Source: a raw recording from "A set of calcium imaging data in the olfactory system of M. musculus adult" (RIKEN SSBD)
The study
The authors use two-photon GCaMP imaging in living adult mice to compare activity during nasal airflow (natural breathing, artificial sniffing or continuous flow) and during odors at several dilutions, in sensory neurons and in mitral/tufted cells of the olfactory bulb.

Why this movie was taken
It is one recording of that collection, a full-field scan of the olfactory bulb in a tracheotomized mouse given butyric acid (1:100, from the file name) under artificial sniffing (one cycle per 0.6 s, inferred). GCaMP3 (brighter when calcium rises) is thought to be in mitral/tufted cells, here their dendrites in glomeruli (inferred). Both panels show the same 509 x 509 µm field. Left: fluorescence in gray. Right: dF/F against the mean of 48-53 s; black no change, red to yellow to white increase, blue to cyan decrease. 88 frames, 0.429 s apart, 39.9 to 77.3 s of an 81 s recording. Odor times were not recorded; onset near 55 s is only inferred from sampled trials of the series. Frames are 3-frame running means, with no motion or bleaching correction; single sniffs cannot be resolved and flicker may be aliasing.

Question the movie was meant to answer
Does fluorescence change across the field around the inferred odor time, and if so where, in which direction and for how long?

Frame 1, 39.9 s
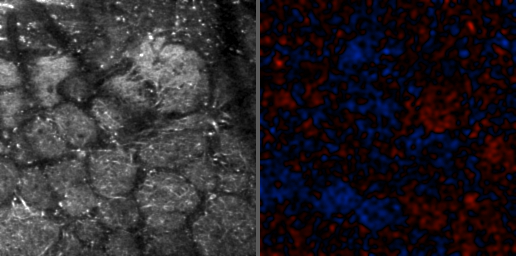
This is the glomerular layer of the olfactory bulb, where smell information first crosses a synapse. Axons of sensory neurons expressing the same odorant receptor converge on one glomerulus and release glutamate onto the apical dendritic tufts of its mitral and tufted cells, while local interneurons inhibit both sides. GCaMP3, probably in those tufts, outlines the glomeruli as rounded patches of neuropil, some threaded with fine dendrites. The dark rims between them probably hold unlabelled juxtaglomerular cells, and the dark bands near one edge are probably blood vessel shadows.

Butyric acid, a short-chain fatty acid, should engage only the glomeruli whose receptors bind it. Because the mouse is tracheotomized, the artificial sniff sets nasal airflow independently of breathing. Airflow alone can drive sensory axons in many glomeruli in other work (summarized in PMC13116878), so the bulb need not be silent before odor.

The bulb now appears to be in its pre-odor state, about 15 s before the inferred onset. Calcium departs only weakly from the later reference period, but partly glomerulus by glomerulus: it is slightly higher in part of the large bright glomerulus and slightly lower in two adjoining smaller ones and a few others. This suggests unit-specific fluctuation in ongoing activity, perhaps airflow-driven; a single moment cannot tell a brief fluctuation from slow drift, bleaching or slight tissue movement.

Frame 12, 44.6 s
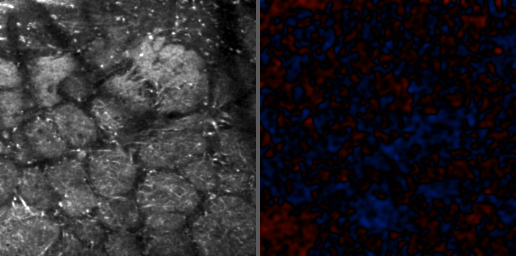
The glomeruli stay in their pre-odor state, with weak calcium fluctuations and no sustained response. The two small adjoining glomeruli that began low are slightly raised within about a second, along with much of the surrounding glomerular field. A second weak rise near 42.5 s favors a central round glomerulus and its neighbors, then fades by the next sampled moment. By 44.6 s one of the two small glomeruli is low again, while the large one at the field's corner is slightly high.

Swings of only about 5-7% that reverse within a second or so cannot be bleaching, which goes one way. Their partial match to glomerular borders hints at shared input to the tufts of each glomerulus, perhaps ongoing sensory drive from airflow shaped by local inhibition. However, aliased sniff cycles or slight tissue movement could also produce them, so they mainly set the noise level an odor response must exceed.

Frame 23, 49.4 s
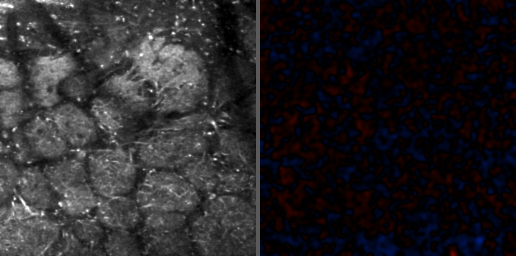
The glomeruli are still in their pre-odor state, but one oval glomerulus, crossed by fine dendrites, shows a clearer spontaneous rise than its neighbors. Its calcium is weakly raised at 46.3 s, fills most of its outline from 46.8 to 48.1 s at roughly 6-8%, is about half gone by 48.5 s, when several neighbors are faintly raised, and is back at reference by 48.9 s. A smaller glomerulus at the field's edge is low at first, then slightly high as the oval one fades.

A rise confined to one glomerulus suggests shared drive to its mitral/tufted tufts, probably from airflow-sensitive or spontaneously active sensory axons, with local inhibition perhaps helping to end it. The horizontal band of change near the vessels around 46.5 s is probably brief tissue movement during the scan; the glomerulus stays raised after the band has gone, so that jolt alone does not explain it.

The quiet at 49.4 s is partly built in, because this moment lies within the reference period.

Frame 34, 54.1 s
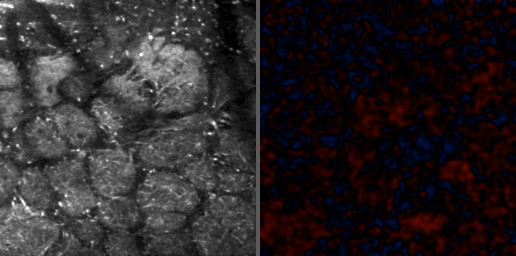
The glomeruli are still mostly in ongoing activity, but their fluctuations become more separate as the inferred onset approaches. Calcium dips weakly in the oval glomerulus crossed by dendrites from about 51.9 s, is lowest near 53.2 s along with the central round one, and is near reference in both by 54.1 s. Meanwhile the large corner glomerulus is raised at 53.2 and 54.1 s, and at 54.1 s two small glomeruli bordering the oval one, beside and beneath it, are also raised.

Opposite signs in neighbors argue against bleaching or a field-wide brightness change. They suggest that each glomerulus's mitral/tufted tufts follow their own balance of sensory drive and inhibition. The dips could reflect weaker airflow-driven input or stronger inhibition from periglomerular cells; the movie cannot separate these.

The newest rises come just before 55 s, but are weak and similar to earlier spontaneous ones, so I would not yet call them odor responses. Persistence would be the test.

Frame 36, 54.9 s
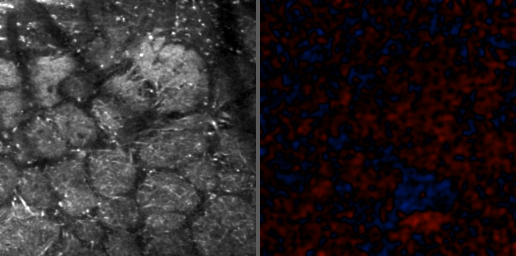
Neighboring glomeruli now move in opposite directions, though still weakly enough to be ongoing activity rather than an odor response. In the oval glomerulus crossed by dendrites, calcium falls again: patchy lows at 54.1 and 54.5 s merge to cover most of its territory by 54.9 s. The small glomerulus just beneath it stays raised throughout, highest near 54.5 s, with the sign reversing at their shared border. The change fills both outlines rather than only tracing their edges, which argues against a simple sideways shift, though a small focus change remains possible.

Local interneurons may be suppressing the oval glomerulus's tufts while its neighbor is driven, but independent sensory inputs would look the same.

The other pre-onset rises do not hold: the small glomerulus beside the oval one and the large corner one both fade by 54.9 s. Only the lower glomerulus partly passes the persistence test, and frame averaging helps stretch its rise.

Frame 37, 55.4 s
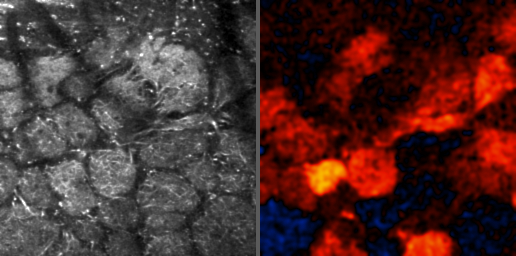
A subset of glomeruli has abruptly switched on, most likely the start of the butyric acid response: the rise appears within about one frame, near the inferred onset, and far exceeds earlier fluctuations. GCaMP is highest in one small glomerulus, at roughly +60%, followed by the larger of two lower ones and one at the field's edge, with the round central neighbor of the leading one and several others close behind. Brightening in the raw fluorescence confirms the strongest rises. Sensory axons whose receptors detect the odor are probably releasing glutamate together, depolarizing each glomerulus's mitral/tufted tufts and letting calcium in. A bundle of processes beside the large bright glomerulus also rises, together with the part of that glomerulus nearest the activated edge; these are probably dendrites or axons of activated cells, with some out-of-focus light from active neighbors possible.

Two large corner glomeruli fall weakly and the oval one stays patchily low, which may reflect lateral inhibition through interneurons or reduced ongoing drive. The small glomerulus beneath the oval one has faded while the next one down lights up, so its earlier rise was probably spontaneous. Frame averaging blurs the exact onset.

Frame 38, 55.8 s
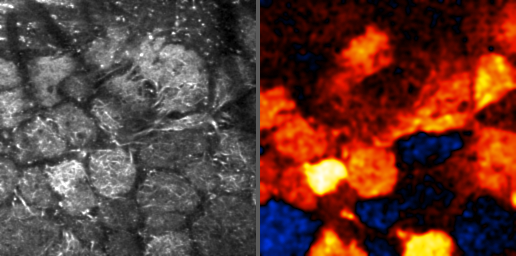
The same odor-activated glomeruli rise further, and no strong new set joins them, so the pattern already chosen by receptor input is filling in. Much of this climb need not be a strengthening response: the leading small glomerulus passes through about two fifths, four fifths and all of its plateau in three successive frames, close to what three-frame averaging makes of one abrupt step. Its group of tufts gains most and brightens visibly in raw fluorescence, while its immediate lower neighbor rises only about a tenth as much. That sharp border fits separate receptor-specific sensory axons driving each group of mitral/tufted tufts.

Suppression deepens too. The two large corner glomeruli fall further, one much more than the other, and the elongated glomerulus below the bundle of processes, barely changed before, is now low although the adjoining bundle rises. Such opposite signs fit odor-recruited interneurons inhibiting tufts that lack strong sensory drive, or their axon inputs. A loss of ongoing drive fits as well: in other imaging of mouse bulb, calcium suppression in mitral/tufted cells nearly always came with less glutamate reaching them (PMC8059884). The oval glomerulus stays only patchily low; because its dip preceded onset, it is weaker evidence for odor-driven inhibition.

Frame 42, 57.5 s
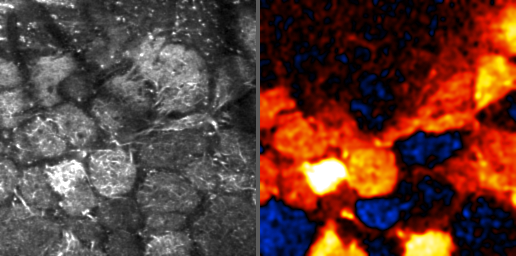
The odor response is splitting by time course: most activated glomeruli hold their calcium, but one switches off early. That glomerulus, bordering the large bright one on the side away from the bundle, peaks near 56.2 s at roughly +60%, falls through 56.7 and 57.1 s and is near reference by 57.5 s, dimming in raw fluorescence too. The dendrite-threaded neuropil below it makes a smaller rise of about 20% and shuts off with it, dipping patchily below reference at the end. Because their neighbors persist, the odor or airflow has probably not simply stopped. Local inhibition of tufts or sensory axon terminals could have overtaken excitation, or their receptors may have adapted.

The leading small glomerulus reaches the top of the display scale at 56.2 s and stays there; its raw fluorescence, though partly saturated, also looks level. The central round one eases after 56.2 s. Along the field's edge, the glomerulus next to the bundle levels off at once, while the next one along keeps climbing to about 57.1 s, perhaps through slower sensory recruitment.

The small glomerulus beneath the central round one becomes more suppressed beside this active neighbor, favoring odor-driven inhibition, although lost ongoing drive remains possible.

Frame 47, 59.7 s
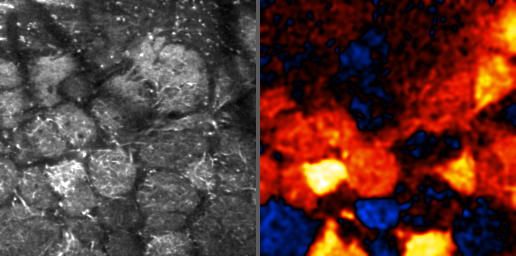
The odor response is changing its membership: one glomerulus is recruited late while several early responders relax. The wedge-shaped glomerulus beyond the tip of the elongated suppressed one was only modestly raised at 57.5 s. It begins to stand out at 58.4 s, climbs steeply by 58.8 s and levels off near 59.2-59.7 s, brightening in raw fluorescence too. Its neighbor at the field's edge weakens meanwhile, so this is not spread across a border. About 3 s after the main onset, slower sensory recruitment or release from local inhibition could drive its tufts; an odor-offset effect cannot be excluded because odor timing is unknown.

The central round glomerulus declines steadily and the leading small one drops just below the display ceiling, probably through adaptation or growing inhibition. The two strong lower glomeruli largely hold.

Suppression also diverges. The elongated glomerulus recovers toward reference as the adjoining bundle fades, perhaps partly from a small focus change, whereas the small one beneath the central glomerulus stays low. Inhibition therefore does not simply track its active neighbor's strength.

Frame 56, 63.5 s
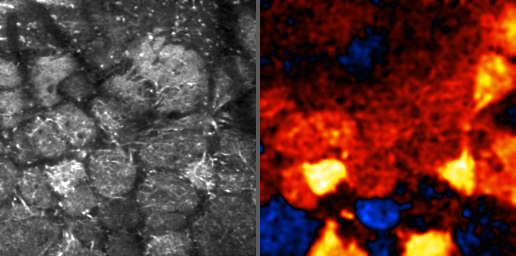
The odor response is settling into a sustained pattern, more than 8 s after onset, while individual glomeruli still follow their own courses. The late-recruited wedge-shaped glomerulus climbs slowly and is brightest by 63.5 s, so its rise was not brief. The leading small glomerulus, the two strong lower ones and the two strong ones along the edge largely hold or sag slowly, which suggests that sensory drive continues or outlasts the odor. The central round glomerulus sinks to a weak rise, probably through adaptation or inhibition.

Suppression lifts selectively. The large glomerulus in the corner below the wedge, never more than a few percent low, drifts to reference, whereas the opposite corner one and the small one beneath the central glomerulus stay about 10-15% low, so inhibition or lost drive is not ending everywhere.

The elongated glomerulus reverses sign: low after onset, it crosses reference near 60 s and reaches roughly +17%, and the dendrite-threaded neuropil recovers to a similar level. From 62.3-63.1 s a thin process links the wedge's tip toward the bundle, possibly an active dendrite or axon. The same slow reversal recurs in two repeat trials, so a delayed odor response, through slow sensory recruitment or waning inhibition, explains it better than drifting focus.

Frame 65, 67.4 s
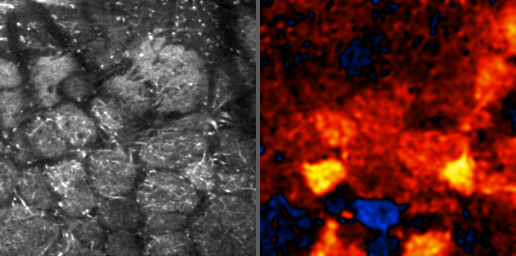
The odor response begins to collapse, probably as sensory drive falls at odor or airflow offset. The strong pattern barely changes until 67.0 s, and then by 67.4 s the leading small glomerulus, the two strong ones along the edge and the two lower ones all weaken, about 12 s after onset; several lose about a third of their rise in one averaged frame. The wedge falls least among the strong responders near it. Such synchrony points to a shared loss of input rather than separate adaptation, and repeat trials collapse at the same moment, as expected of a timed stimulus.

Suppression relaxes together with excitation in both lower corner glomeruli, which fits less recruited inhibition. The small one beneath the central glomerulus stays low, so its inhibition or lost drive outlasts the drop.

The elongated glomerulus is at its highest, roughly +30%, but it got there by a slow climb during the odor period, from about 17% at 63.5 s, as did the dendrite-threaded neuropil. This is a delayed odor response, not a rebound. The oval glomerulus is different: near reference until 67.0 s, it turns positive just as the others fall, so it is the better candidate for offset excitation. The tissue creeps by about half a micrometer here, but the elongated glomerulus follows the same course in repeat trials whose tissue is steadier, so focus is an unlikely cause.

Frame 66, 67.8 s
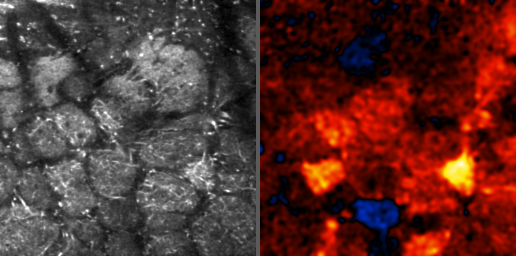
The odor response keeps collapsing in most glomeruli, but the late-recruited wedge-shaped one breaks away. Calcium falls further in the leading small glomerulus, the strong ones along the edge and the two lower ones, which still fits loss of sensory drive, with frame averaging and GCaMP3 decay stretching the fall. The wedge holds, or recovers slightly, and is now clearly the most active. The early responder adjoining the leading small glomerulus and the dendrite-threaded neuropil also hold, at a weaker level. These tufts may keep receiving slower sensory input, or be released from inhibition as their neighbors quieten.

Suppression also splits further. Both lower corner glomeruli do not just return to reference but pass it, to roughly 8-13% above, so they join the oval one in rising as the odor response ends. Release from inhibition, or a return of airflow-driven input, could lift their tufts. The small glomerulus beneath the central one stays low, so its inhibition or lost drive is slower to end.

The elongated glomerulus loses a large part of its slowly built rise within one frame, falling with the strong responders. Its late excitation therefore probably depended on the odor, rather than following its removal.

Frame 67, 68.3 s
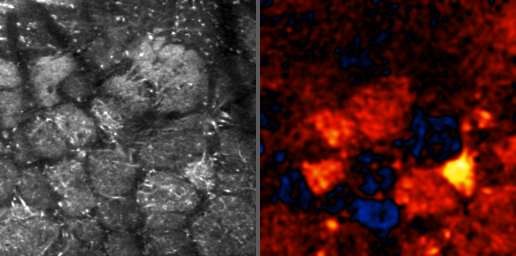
The odor-driven network keeps winding down, but the glomeruli now diverge. Calcium drops toward reference in the two strong lower glomeruli and weakens in the leading small one and along the edge, as expected when sensory drive fades and GCaMP3 decays. The thin process near the bundle fades too. The wedge barely changes and the early responder adjoining the leading glomerulus holds, so their tufts probably still receive input or are less inhibited.

The central round glomerulus, an early responder, now dips patchily below reference, as does the one on the leading glomerulus's far side. This could be inhibition outlasting excitation or weaker ongoing drive. The small one beneath the central glomerulus remains low, though only about half as deeply as during the odor.

The elongated glomerulus drops from roughly +30% to patchily low within two frames. Because the fall matches the strong responders in time and recurs in repeat trials, it is more likely loss of a late odor response, followed by suppression, than a change of focus. By contrast, the oval glomerulus next to it becomes more evenly raised within its border, at over 20%, and both lower corner glomeruli stand about 12-15% above reference. Release from inhibition could lift all three, though they would need to persist to count as lasting offset excitation.

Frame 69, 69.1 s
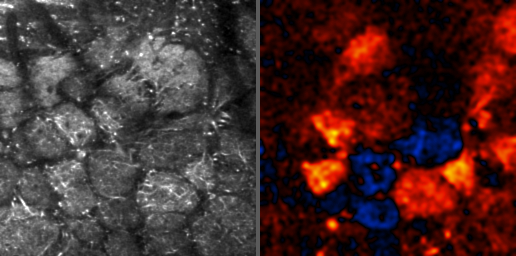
The odor response is now reorganizing after the probable offset: a new glomerulus switches on while the wedge finally declines. The glomerulus bordering the large bright one, on the side away from the bundle, goes from patchily low at 68.3 s to weakly raised at 68.7 s and clearly raised by 69.1 s, brightening in raw fluorescence too. It appears to be the one that responded briefly at onset and then shut off, so release of its tufts from inhibition, or renewed sensory input, could give an on-off pattern. Persistence must confirm this.

The wedge dims in both panels, so its holding out was probably a delayed decay rather than lasting drive. The leading small glomerulus regains some calcium, so the wind-down is not uniform.

Suppression deepens and fills the elongated and central round glomeruli, while the adjacent oval one stays raised. The steady, border-limited spread favors inhibition or lost drive over a passing focus shift, without excluding focus. The dendrite-threaded neuropil fades.

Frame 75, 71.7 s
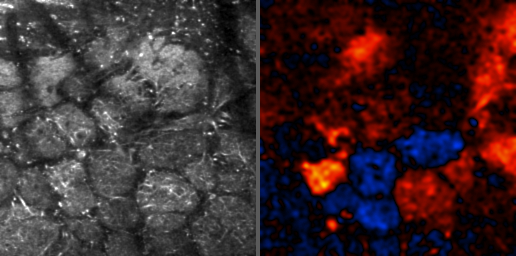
The glomeruli are leaving the odor response at different rates, and several are active again after a dip. The leading small glomerulus and those along the edge do not simply linger: they fell sharply to about 68.3 s and then regained calcium over the next 2-4 s, the leading one from roughly 36 to 50% and the edge one beside the bundle from 10 to nearly 30%. This second, weaker phase, which repeat trials share, suggests renewed input after the main offset, perhaps from lingering odor in sensitive receptors, or excitation recovering as inhibition fades.

The late off-phase rises also pass the persistence test. The glomerulus that responded briefly at onset stays raised from 69.1 s, peaks near 70.4 s and has only begun to ease by 71.7 s, outlasting its first burst. The oval one has stayed positive for about 4 s and is fading slowly. Both fit offset excitation, through release from inhibition or renewed sensory input. The two lower corner glomeruli, by contrast, are back at reference, so their overshoot was brief.

The wedge collapses from 68.7 to 70.4 s, then weakens slowly, so its input probably ended later than its neighbors'. The early responder adjoining the leading small glomerulus also held until about 69.6 s and now fades to a rim.

Suppression now fills the central round glomerulus and holds in the elongated one and the one beneath the central. Lasting seconds beside raised neighbors, it favors prolonged inhibition or lost ongoing drive over brief focus shifts. Fainter lows spreading elsewhere could include bleaching.

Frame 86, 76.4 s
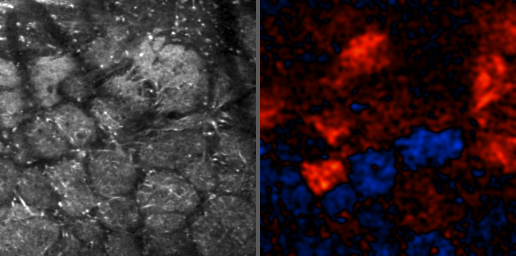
The glomeruli are slowly returning toward baseline, and the after-effects of the odor separate by how long they last. The oval glomerulus, already well below its 69 s peak, loses much of its remaining offset rise between 72.1 and 73.4 s, and the wedge's remnant fades with it. The on-off glomerulus beside the large bright one stays clearly raised, now for over 7 s, so its tufts probably still receive excitation or remain disinhibited. The leading small glomerulus declines gradually, and activity along the edge weakens too. GCaMP3 should decay within about a second of calcium falling, so this slow tail suggests lingering odor or continued local excitation.

Suppression splits by origin. The small glomerulus beneath the central round one, low since the odor period, recovers unevenly to near reference by 76.4 s. The central and elongated ones, which turned strongly low only after the probable offset, stay low. This suggests a separate, slower process, perhaps prolonged inhibition or sensory axons left adapted with less airflow-driven input.

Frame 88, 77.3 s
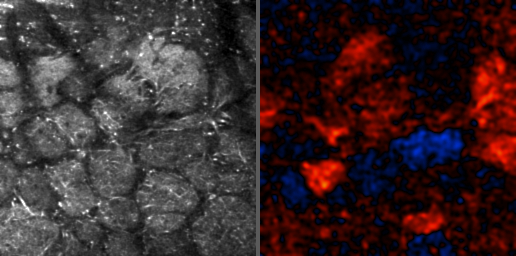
The late suppression may be starting to lift glomerulus by glomerulus. The central round glomerulus climbs part of the way back toward reference by 77.3 s, as does the leading one's lower neighbor, while the elongated one and the one on the leading glomerulus's far side stay low. The lows of the central and elongated glomeruli began together, so inhibition or lost sensory drive may recover locally. But the change rests on the last second, and in one repeat trial the central glomerulus is still fully low at this time, so its timing is not fixed by the odor.

The on-off glomerulus keeps weakening, more than 8 s after switching on, as its excitation or disinhibition wanes. The leading glomerulus holds and the edge glomeruli remain weakly raised, so the network has not reached rest.

The small glomerulus beneath the oval one rises to about 20% within its border, while the next one down stays slightly low. Because it also rose before odor, this is probably ongoing activity returning. Faint rises across the lower field and around the bundle could instead reflect slight tissue movement or focus change.

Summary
Sensory axons expressing one receptor converge on one glomerulus and excite its mitral/tufted tufts, while local interneurons inhibit tufts and axon terminals. GCaMP3, probably in those tufts, reports the balance as calcium.

From 39.9 to 54.9 s the glomeruli showed weak, second-long fluctuations, sometimes opposite in neighbors, probably ongoing activity plus some movement. At 55.4 s a subset switched on within about one frame, probably as butyric acid arrived. Excitation was mostly sustained to 67.0 s, but one glomerulus shut off by 57.5 s, the central round one faded gradually, a wedge-shaped one climbed from about 57 s, most steeply at 58.4-58.8 s, and an elongated one went from low to roughly +30%. Other glomeruli fell below reference, consistent with lateral inhibition or lost ongoing drive.

From 67.4 s most responses collapsed together, probably after odor or airflow ended. The wedge and one early responder outlasted them until about 69-70 s. The on-off and oval glomeruli rose late, both lower corner ones briefly overshot reference, the leading and edge glomeruli regained some calcium after 68.3 s, and the central and elongated ones became suppressed. By 77.3 s many glomeruli were near reference, but several remained raised or low.

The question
Yes: fluorescence changes around the inferred odor time, in both directions and glomerulus by glomerulus. Increases begin at 55.4 s in the leading small glomerulus, the central one, two lower ones and glomeruli along the edge, with a main phase of about 12 s; the leading and edge ones then dip, recover partly and are still raised at 77.3 s. Decreases develop in the lower corner glomerulus on the leading one's side (about 10-15%), only weakly in the other corner (a few percent), and in the one beneath the central glomerulus, the last persisting about 20 s. Compare 54.9, 59.7, 66.6, 68.3 and 70.4 s.

The movie answers where, direction and approximate duration clearly. Trials 4 and 6 repeat the onset, the collapse and nearly every glomerulus's time course, so these are locked to the stimulus and not chance activity or focus shifts. Attribution to odor rather than a paired airflow change stays partial: odor times are unrecorded and none of these trials is a blank. Bleaching or movement may still shape the weakest late changes.

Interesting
1. The glomerulus bordering the large bright one fired briefly at onset, dipped below reference, then rose again from 68.7 s for over 8 s. This could mean inhibition during odor and release at offset, or sensory input with the same on-off course; in other work suppressed mitral/tufted calcium nearly always came with reduced glutamate input (PMC8059884). Sure of the pattern, which repeats in trials 4 and 6, unsure of the cause. Vary odor duration with logged valve times; image glutamate and calcium together; locally block GABA receptors.

2. The wedge began its main climb about 2 s late, rose slowly for several seconds and collapsed at 68.7-70.4 s, after most others. Its receptors may have low affinity or its sensory input may build over repeated sniffs, as glutamate input to some glomeruli does in other work (PMC8059884); disinhibition is an alternative. Sure of the late rise, which repeats with some variation in speed. Repeat across dilutions while imaging sensory axon terminals.

3. The elongated glomerulus reversed twice: about 5% low after onset, above reference from about 60 s to a peak of roughly +30% at 67 s, then about 10% low within 3 s of the collapse and still low at 77.3 s. Slow sensory recruitment overcoming early inhibition, followed by adaptation or prolonged inhibition, would fit. Sure of the pattern, since trials 4 and 6 show it with stable tissue; unsure of the mechanism. Image axons and tufts together, and test with airflow stopped.

